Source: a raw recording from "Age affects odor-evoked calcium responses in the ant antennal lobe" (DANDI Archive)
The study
The authors image odour-evoked calcium signals in the antennal lobe of living clonal raider ants (Ooceraea biroi), using five general odorants, two alarm pheromones and paraffin oil solvent, in ants about two weeks old (nurse-like) or two months old (forager-like), to ask whether odour coding differs with age.

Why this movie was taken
It is one of many recordings across odours, concentrations and ages. This worker, 61 days old, received 48% ethylpyrazine, a general odorant, triggered from 2.4 to 7.4 s. GCaMP6s (brighter when calcium rises) is in Orco-positive olfactory sensory axons in the glomeruli. Right antennal lobe; up is lateral, right is anterior, though the picture may be rotated or mirrored. Top row: mean of 4 planes 25-70 µm deep; bottom: 4 planes 85-130 µm deep. Left: fluorescence, contrast set separately per row; right: dF/F against the first 3 volumes (dark grey no change, brighter a rise, black a fall). Two-photon, 40 volumes 1.21 s apart, 0 to 47.18 s; 0.385 µm per pixel. Only 8 of 33 planes are used. Planes are aligned in x and y only; depth shifts can cause flicker or mottling, and bleaching can cause slow dimming.

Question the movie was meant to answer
Does calcium in the sensory axons change around the ethylpyrazine stimulus, and if so where, when and for how long?

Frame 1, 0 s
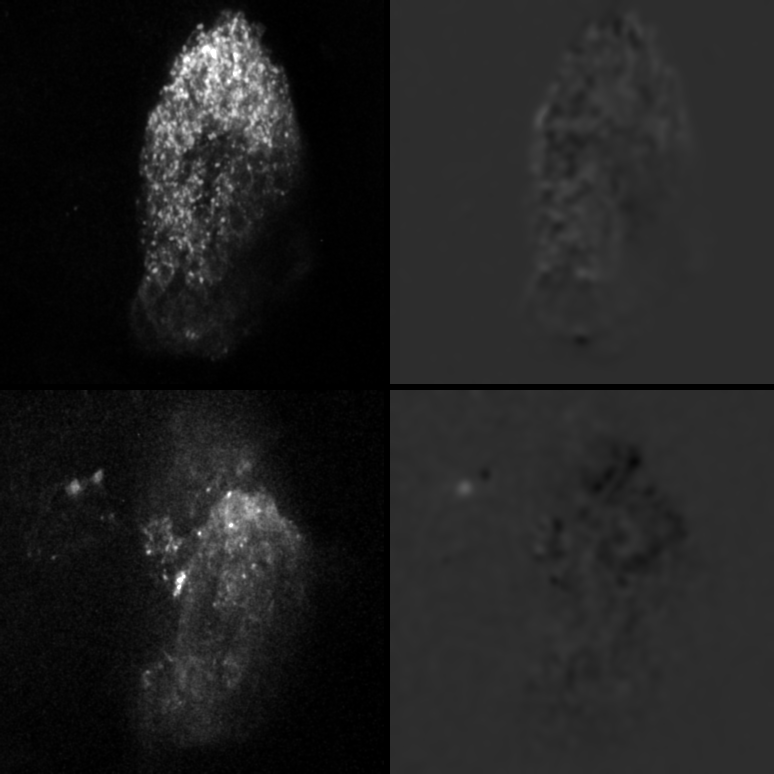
The antennal lobe is the ant's first olfactory relay. Sensory neurons in the antenna carry odorant receptors paired with the co-receptor Orco, and in insects generally, axons sharing a receptor type converge on one glomerulus, where they contact local interneurons and projection neurons. Clonal raider ants have roughly 500 glomeruli. When ethylpyrazine opens its receptors, the neurons fire and calcium enters their terminals, so GCaMP6s should brighten in the glomeruli those neurons supply. It reports the input to the lobe; the interneurons and projection neurons are unlabelled. The experiment asks which terminals this odour recruits in a forager-aged worker, and for how long.

No odour has been triggered yet, and the axons are at rest. Their terminals fill the shallower lobe with dense, bright puncta around a dimmer interior, probably where terminals are sparse. Deeper, the labelled axons look more diffuse, with a few bright clusters along one flank. Resting brightness mostly reflects how much sensor and axon is present, with basal calcium contributing. The dF/F maps show only weak mottling and slight deep dips, with no glomerulus-sized rise. The small paired bright and dark spots beside the deep lobe fit tissue shift better than firing, especially as this volume is part of its own baseline.

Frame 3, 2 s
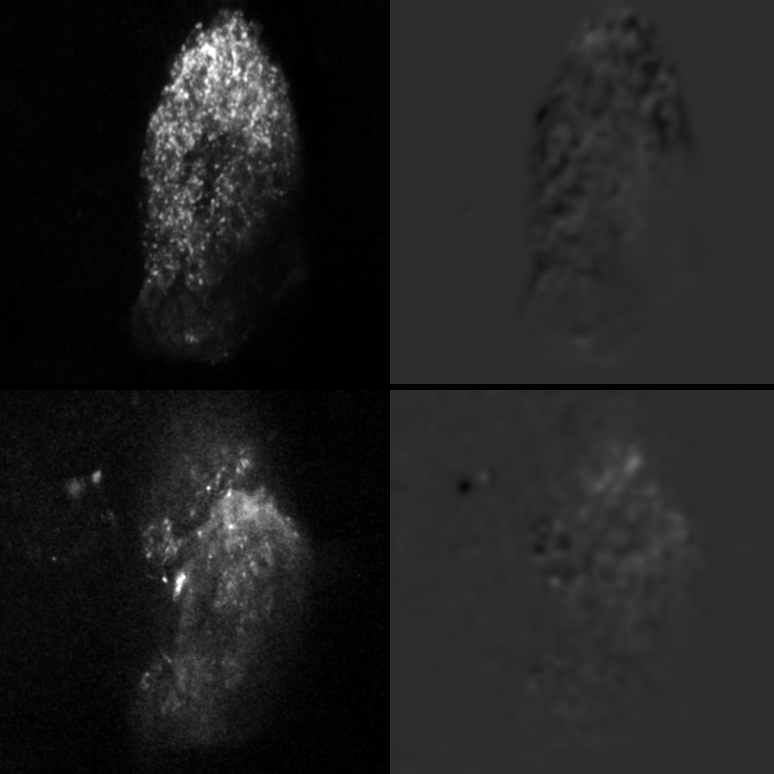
The sensory axons still show no clear odour response. This volume starts about when the trigger opens, so ethylpyrazine has probably had little time to reach the antenna, drive spikes and load the terminals with calcium. At one end of the deep lobe, a streak of labelled processes and the tissue beside it brighten modestly. These same places were dark at 0 s, and the paired spots outside the lobe have swapped sign, while shallow terminals dim along both flanks. Axons sliding slightly in depth, bringing different puncta into the sampled planes, would explain opposite changes in separate places better than a receptor-driven rise, although an early calcium contribution to the deep patch cannot be excluded.

Because this is also the last baseline volume, part of the reversal is built in: the three volumes must average to roughly no change. A real response should outgrow this mottling and hold its place over the next volumes.

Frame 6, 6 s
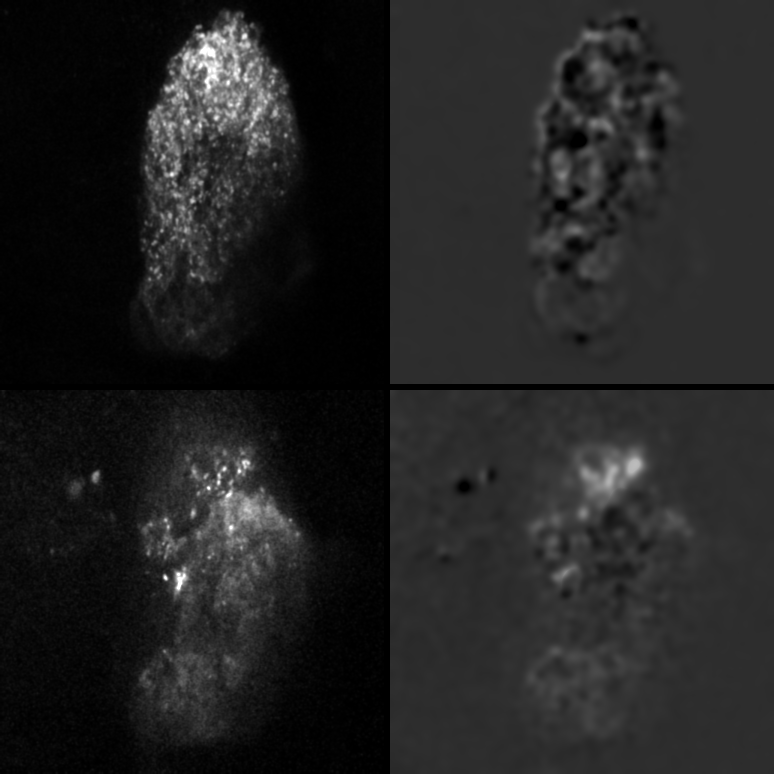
The lobe probably shifted in depth late in the odour pulse, so any calcium entry into the sensory terminals cannot yet be separated from movement. The deep patch at the lobe's end strengthened slightly at 4 s and faded at 5 s, although the trigger stayed open. It then jumped about fourfold at 6 s as a cluster of labelled puncta came into view. In the same volume, glomerulus-sized rises and dips appeared side by side across the shallow lobe, the neighbouring deep core dimmed, and the small spots outside the lobe darkened. Axons entering and leaving the sampled planes would produce this simultaneous, opposed pattern; graded loading of a few receptor-defined glomeruli would not readily do so.

The patch is therefore a poor candidate for an ethylpyrazine response, even though it holds its place. In another ethylpyrazine recording from this ant the corresponding patch stays near baseline throughout, and with 3-hexanone it darkens while deep glomeruli brighten, as a change of sampled depth would make it do. Movement of the ant, perhaps provoked by the odour, could have displaced the brain. A calcium response should grow in one place without following these shifts.

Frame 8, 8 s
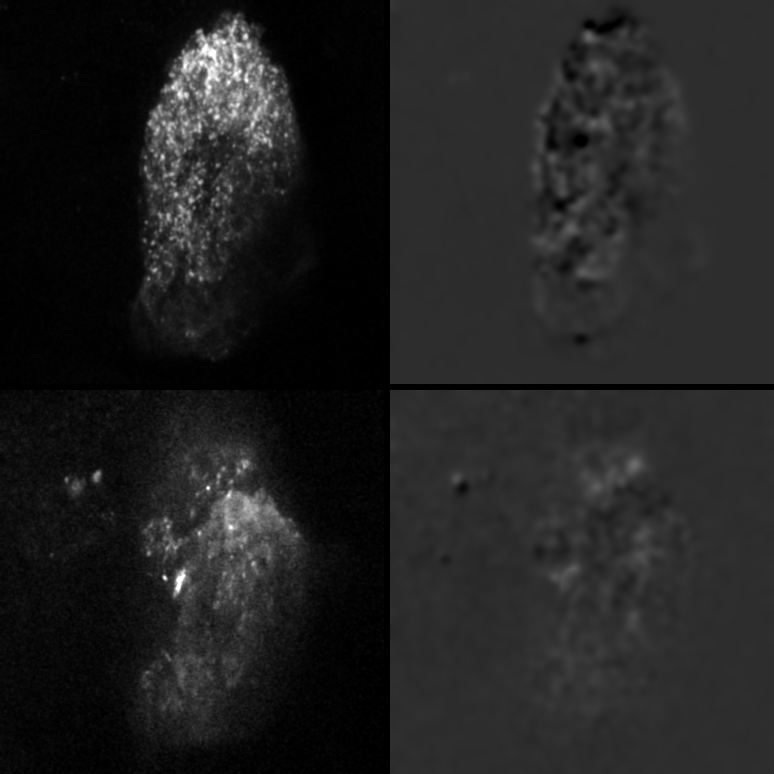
The lobe seems to have held its displaced position through the end of the odour pulse, then largely moved back, and the first hint of calcium in the sensory terminals may now be showing elsewhere. At 7 s the deep patch stayed nearly as bright as at 6 s while the shallow mottling deepened. By 8 s, about a second after the trigger closed, both had collapsed together and the patch's puncta had thinned out. The return is incomplete, with a new dark rim at the shallow lobe's tip.

Decay after odour offset is what a calcium response predicts, but GCaMP6s usually dims gradually, and offset would not erase neighbouring rises and dips across the shallow lobe in the same volume. Axons leaving the sampled planes explain the patch better.

As that movement subsides, two small places in the deep lobe, on the flank away from the bright cluster, stand slightly above their surroundings for the first time, by roughly a tenth and a quarter of baseline. Calcium could be starting to enter the terminals there, although one faint volume is too little to call.

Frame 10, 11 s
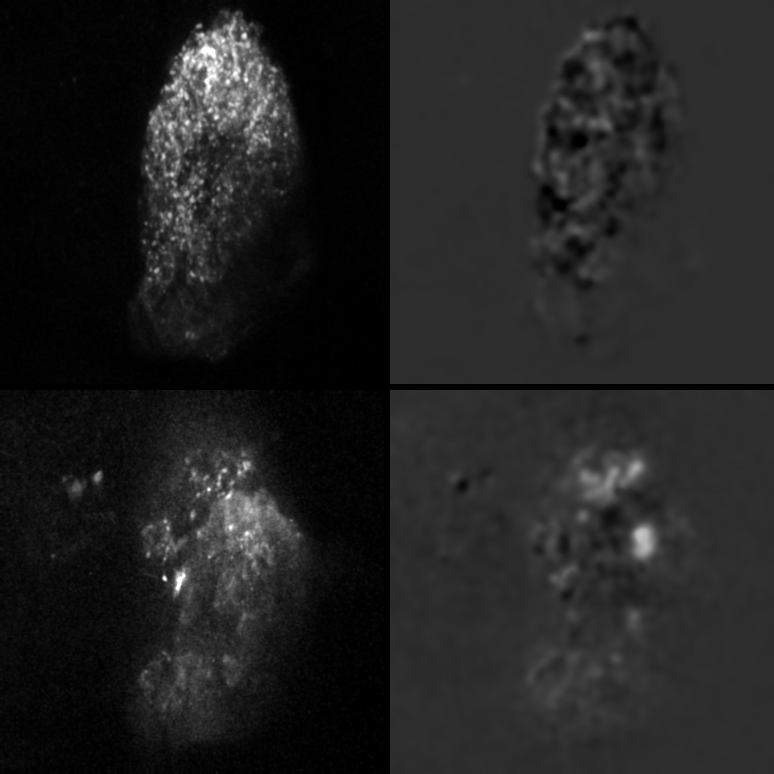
The sensory axons now give the best evidence so far of an odour response, in one deep glomerulus-sized region. A compact rise that was barely hinted at within the 8 s mottling appears at 10 s in the deep core, on the flank away from the bright cluster. It reaches about half above baseline at once and about 70% at 11 s, when it covers roughly 12 by 7 µm. Labelled puncta stand out there in the raw fluorescence. Calcium entering terminals that share a receptor would give this compact, growing signal, and the spot has no matching dark partner, as a simple sideways shift would produce. A smaller, weaker spot farther along the same flank brightens over the same volumes, possibly a second glomerulus.

The rise starts one to two seconds after the trigger closed, so the odour may have reached the antenna late or lingered; slow recruitment or an offset response is also possible. Shallow mottling sharpened at 10 s, but movement is a weaker explanation: the shallow tip's dark rim eased by 11 s while the spot grew, and in another ethylpyrazine recording from this ant, with a quieter lobe, the same place also brightens from about 10 s. The end patch re-brightened too, but it follows the movement.

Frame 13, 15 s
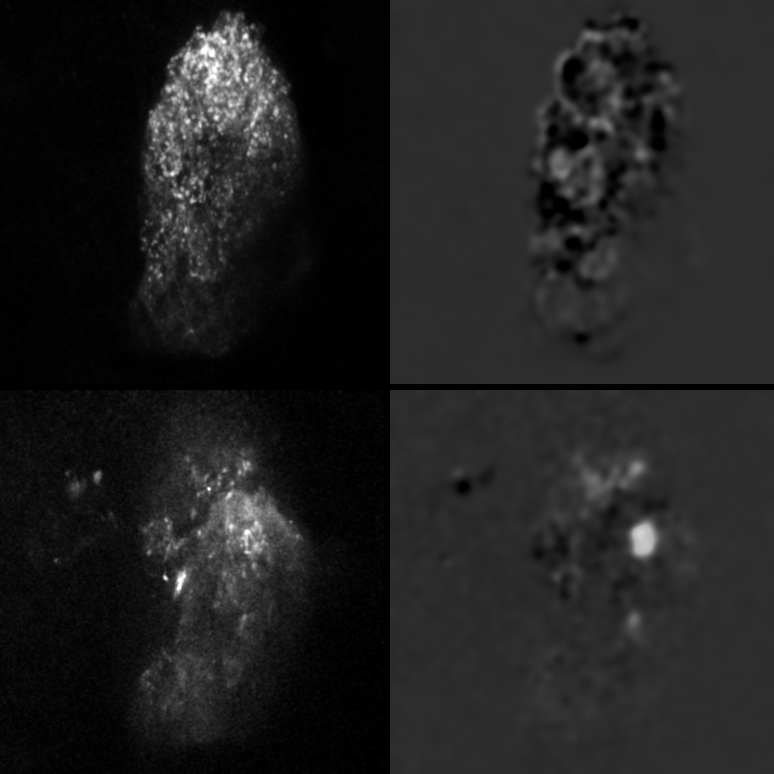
The sensory axons in one deep glomerulus-sized region are still gaining calcium, which makes a response to ethylpyrazine more likely. From 11 to 15 s the compact spot stays in place and grows brighter and fuller, and its puncta stand out more in the raw fluorescence. Meanwhile the surroundings fluctuate. The end patch and a faint rise at the lobe's opposite end dim together after 12 s, and at 15 s the shallow mottling sharpens into paired rings and dips with a dark tip rim, fitting another tissue shift. The spot follows neither change, so movement alone now explains it poorly, although slow drift in depth remains possible.

The trigger closed more than 7 s ago, longer than GCaMP6s decay alone would usually account for, and the signal is still not falling. These terminals are therefore probably still receiving spikes, perhaps because odour lingers at the antenna or their firing outlasts it. A weaker spot farther along the same flank also persists, possibly a second glomerulus.

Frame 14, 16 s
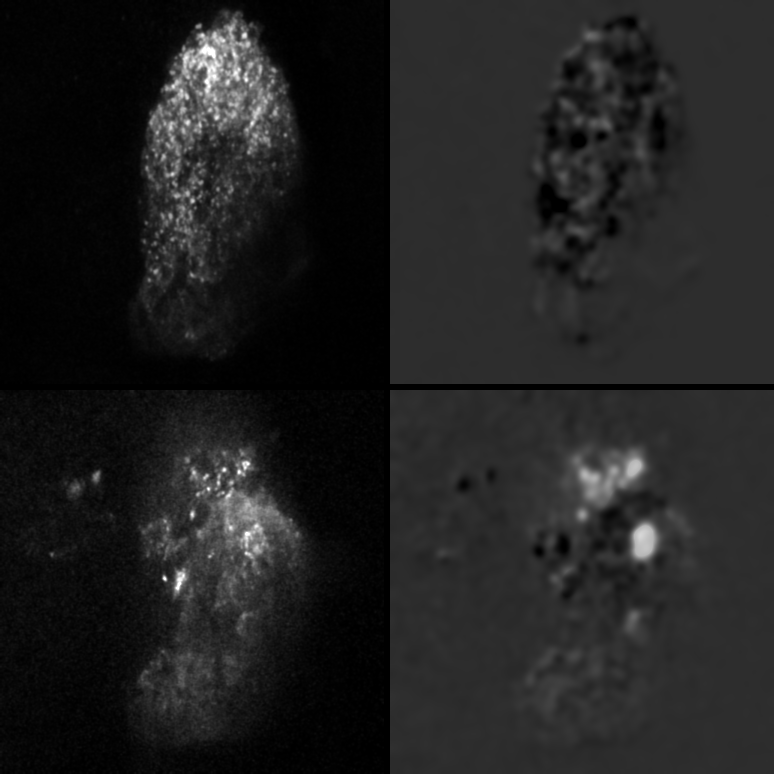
The lobe has probably shifted in depth again, and the compact deep region has held its calcium signal through the shift. Within one volume the end patch brightens sharply as a cluster of labelled puncta comes into view in the raw fluorescence. The neighbouring deep core and a spot on the opposite flank darken, and the shallow lobe's ring-shaped rises at 15 s break up into finer mottling. This repeats the 6 s combination, now more than 8 s after the trigger closed, so axons entering the sampled planes explain the patch better than ethylpyrazine does.

The compact spot stays as bright and in the same place, at about twice its baseline fluorescence, changing only slightly in outline. That is what elevated calcium in one glomerulus's terminals should do when the tissue around them moves. Its rise pauses in this volume, but no decay has begun. The weaker spot farther along the flank also holds its rise through the shift, which keeps it a possible second glomerulus.

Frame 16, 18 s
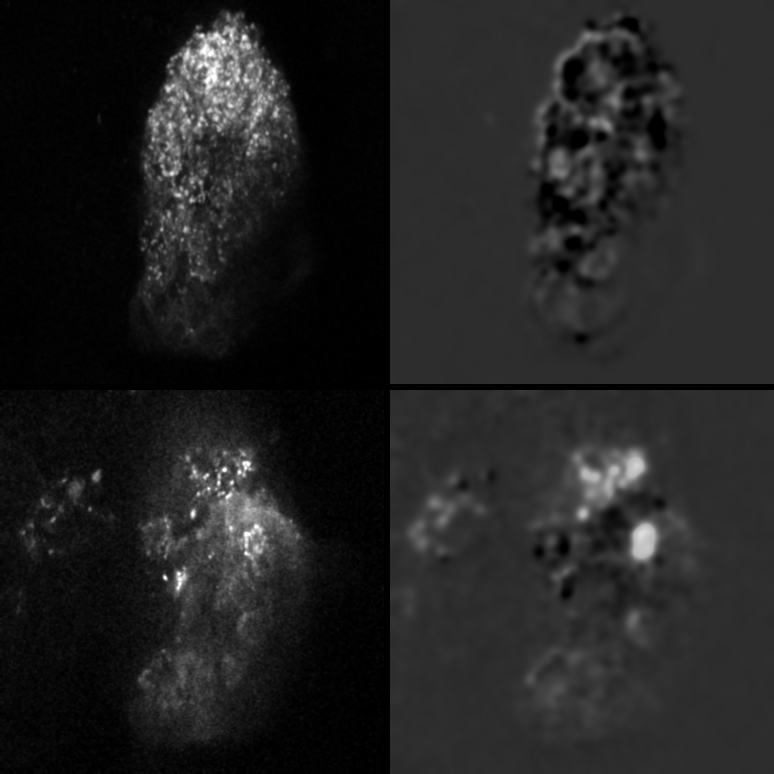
The compact deep region gains a little more calcium signal about 11 s after the trigger closed, while labelled tissue around it moves again. Its position barely changes through 18 s, and its terminals brighten by about a tenth of baseline at 17 s and then hold, although the change map, near its ceiling, makes them look level. Sustained spiking in sensory axons sharing a receptor remains the best explanation, probably because odour lingers or firing outlasts it.

Beyond the lobe's flank, a loose arc of puncta appears at 17 s where only a faint outline was visible before, and strengthens at 18 s. The shallow lobe's rings and dips sharpen at 17 s too and then largely persist, so a depth shift bringing neighbouring tissue into the sampled planes is likelier than newly recruited terminals. A late calcium rise there is not excluded. The end patch stays bright, so its persistence alone cannot identify a response. The weaker flank spot remains faint but steady.

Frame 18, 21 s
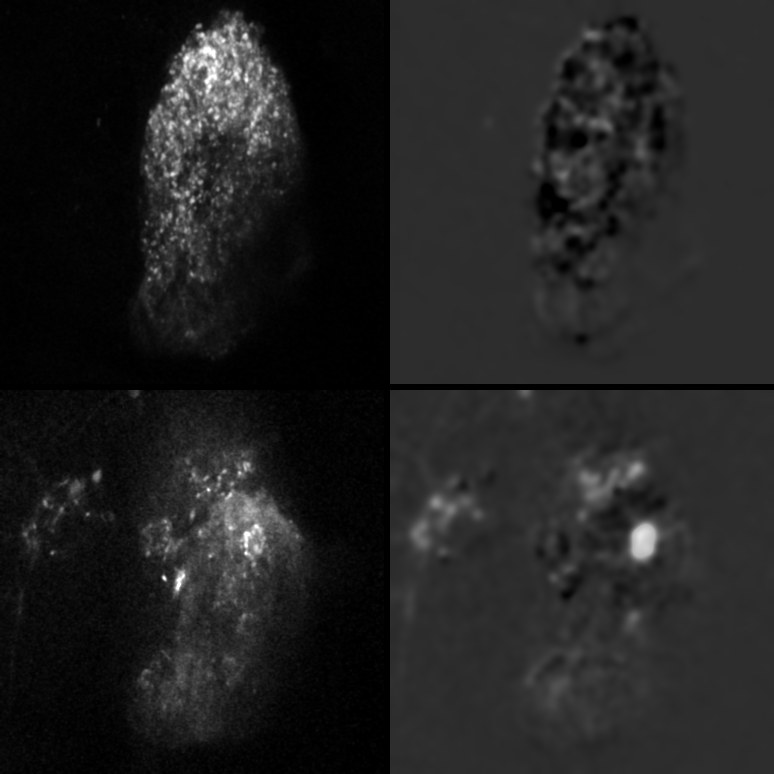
The compact deep region keeps gaining calcium signal as the lobe partly moves back, about 13 s after the trigger closed. Little changes at 19 s, but by 21 s the end patch loses much of its brightness, its puncta thin out, the dark areas in the neighbouring core lighten and the shallow rings soften. These linked reversals again fit labelled axons leaving the sampled planes. The compact spot instead stays fixed and brightens slightly, to about 1.3 times its baseline above rest, with a ring of puncta still distinct in the raw fluorescence. It has now held through both the arrival and the partial withdrawal of the surrounding tissue, which strengthens the case for sustained input to one glomerulus.

The arc beyond the flank does not fade with the end patch, and a thin process trailing from it becomes clearer. One rigid shift therefore cannot explain both; that tissue probably moves separately, although late calcium entry remains possible. The weaker flank spot persists, still unresolved.

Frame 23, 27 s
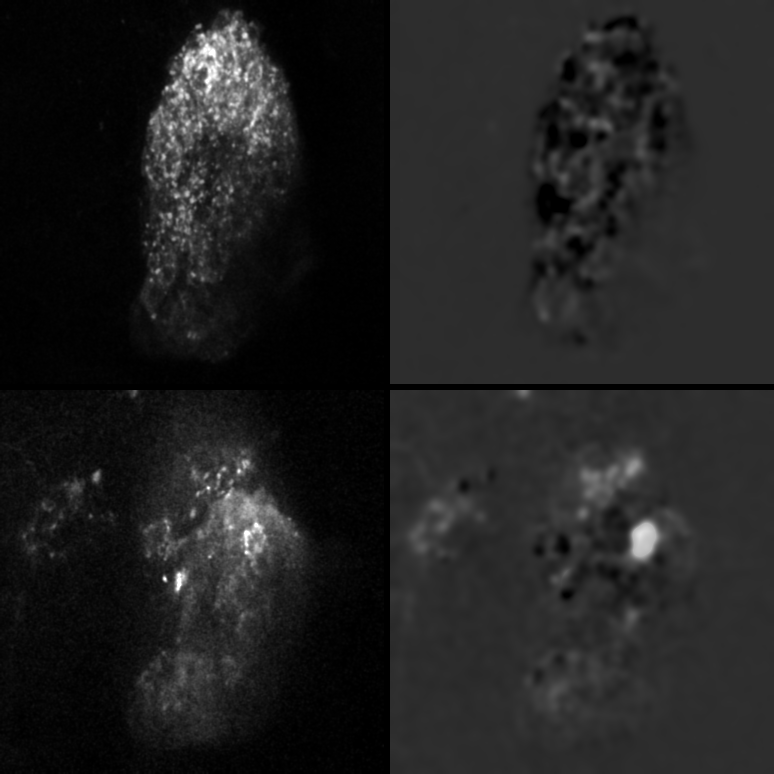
The compact deep region still shows no clear decay almost 20 s after the trigger closed, so the calcium rise in its terminals has outlasted the odour pulse several-fold. The spot stays in place from 21 to 27 s, with only a slightly more irregular outline, and its puncta remain distinct in the raw fluorescence. Sensor kinetics alone would not hold a signal this long. Continued spiking, probably from lingering odour or prolonged receptor-neuron firing, remains the leading explanation.

Around it, the shallow mottling softens and sharpens between volumes, and the end patch fluctuates without a lasting trend, as expected from small depth movements. The shallow dips never clear, however, so the lobe probably has not regained its baseline position, and a lasting displacement could contribute to the compact spot's plateau.

The arc beyond the flank loses about a third of its rise, and its trailing process dims to a faint trace, which fits either tissue leaving the planes or falling calcium. The weaker flank spot is also slightly fainter and remains unresolved.

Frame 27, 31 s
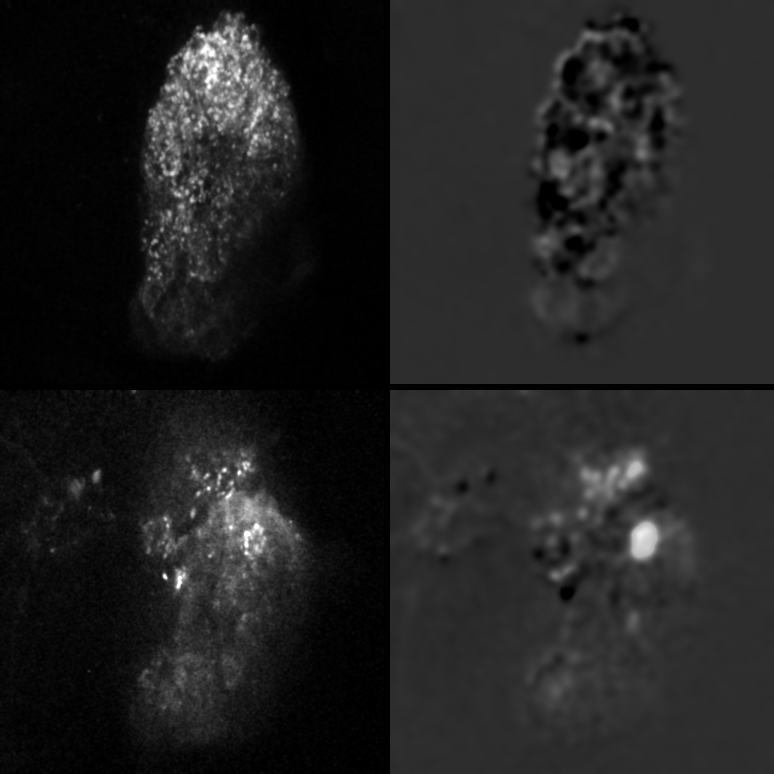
The sensory axons in the compact deep region carry their strongest calcium signal so far about 24 s after the trigger closed, roughly 1.4 times baseline above rest. The spot keeps its place from 27 to 31 s, and its ring of puncta stays distinct in the raw fluorescence. Continued receptor-neuron firing remains the leading explanation, although a lasting change in depth could still add to this plateau. That matters here because a broad, diffuse rise builds beside the spot, on its outer side, over the same volumes. It fluctuates with the end patch, which suggests slow drift of the tissue more than new input.

The tissue around it keeps moving. Bright rims and dips sharpen across the shallow lobe, most at 31 s, while dark areas in the neighbouring deep core partly lighten. Beyond the flank, the arc's puncta thin out and its rise nearly disappears. Its trailing process clears at 28 s and goes again, and a small dip appears at the arc's far end by 30 s. Tissue sliding through the sampled planes explains this better than falling calcium alone.

The end patch is steady to slightly brighter. The weaker flank spot holds about 0.4 of baseline above its surroundings, so a second responding glomerulus remains possible.

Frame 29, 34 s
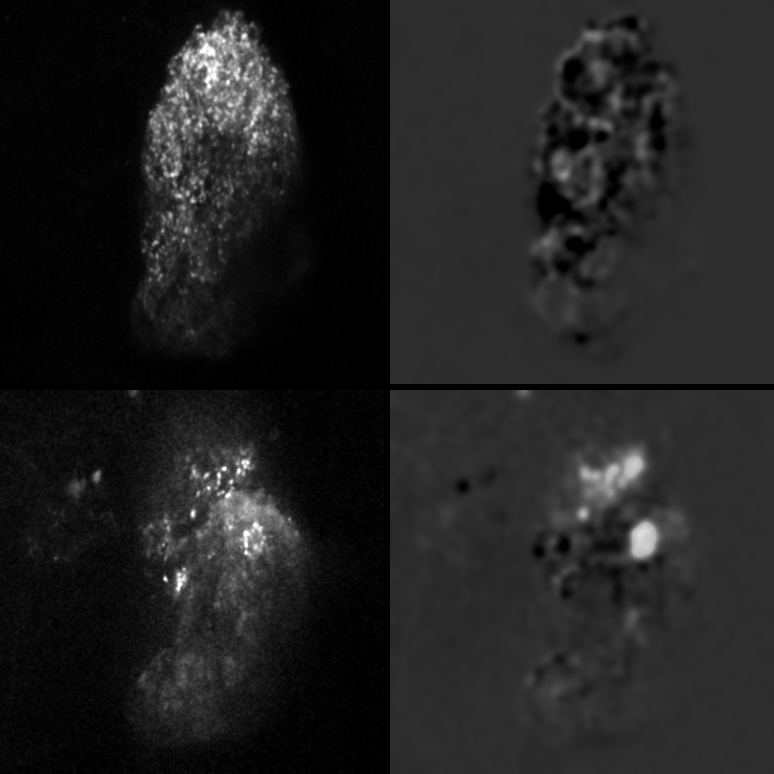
The sensory axons in the compact deep region still hold most of their raised calcium signal about 26 s after the trigger closed. The spot keeps its place and its puncta remain distinct, but at 34 s it is slightly duller and narrower, by about a tenth of baseline. That could be the start of decay as receptor-neuron firing wanes, but one small change during tissue movement is too little to call.

The movement falls between 33 and 34 s, after a quiet volume. The arc beyond the flank loses its remaining rise, the faint rise at the lobe's opposite end dims, the diffuse rise outside the spot weakens, dark bands deepen in the core beside the spot, and the dip next to the bright flank cluster shrinks. A bright speck well outside the lobe, in view from 19 to 30 s, also returns. Such scattered, opposed changes within one volume fit axons sliding in depth better than calcium changing in several glomeruli at once. The end patch stays bright. The weaker flank spot stays faint but keeps its rise through the shift, so a second responding glomerulus remains possible but unproven.

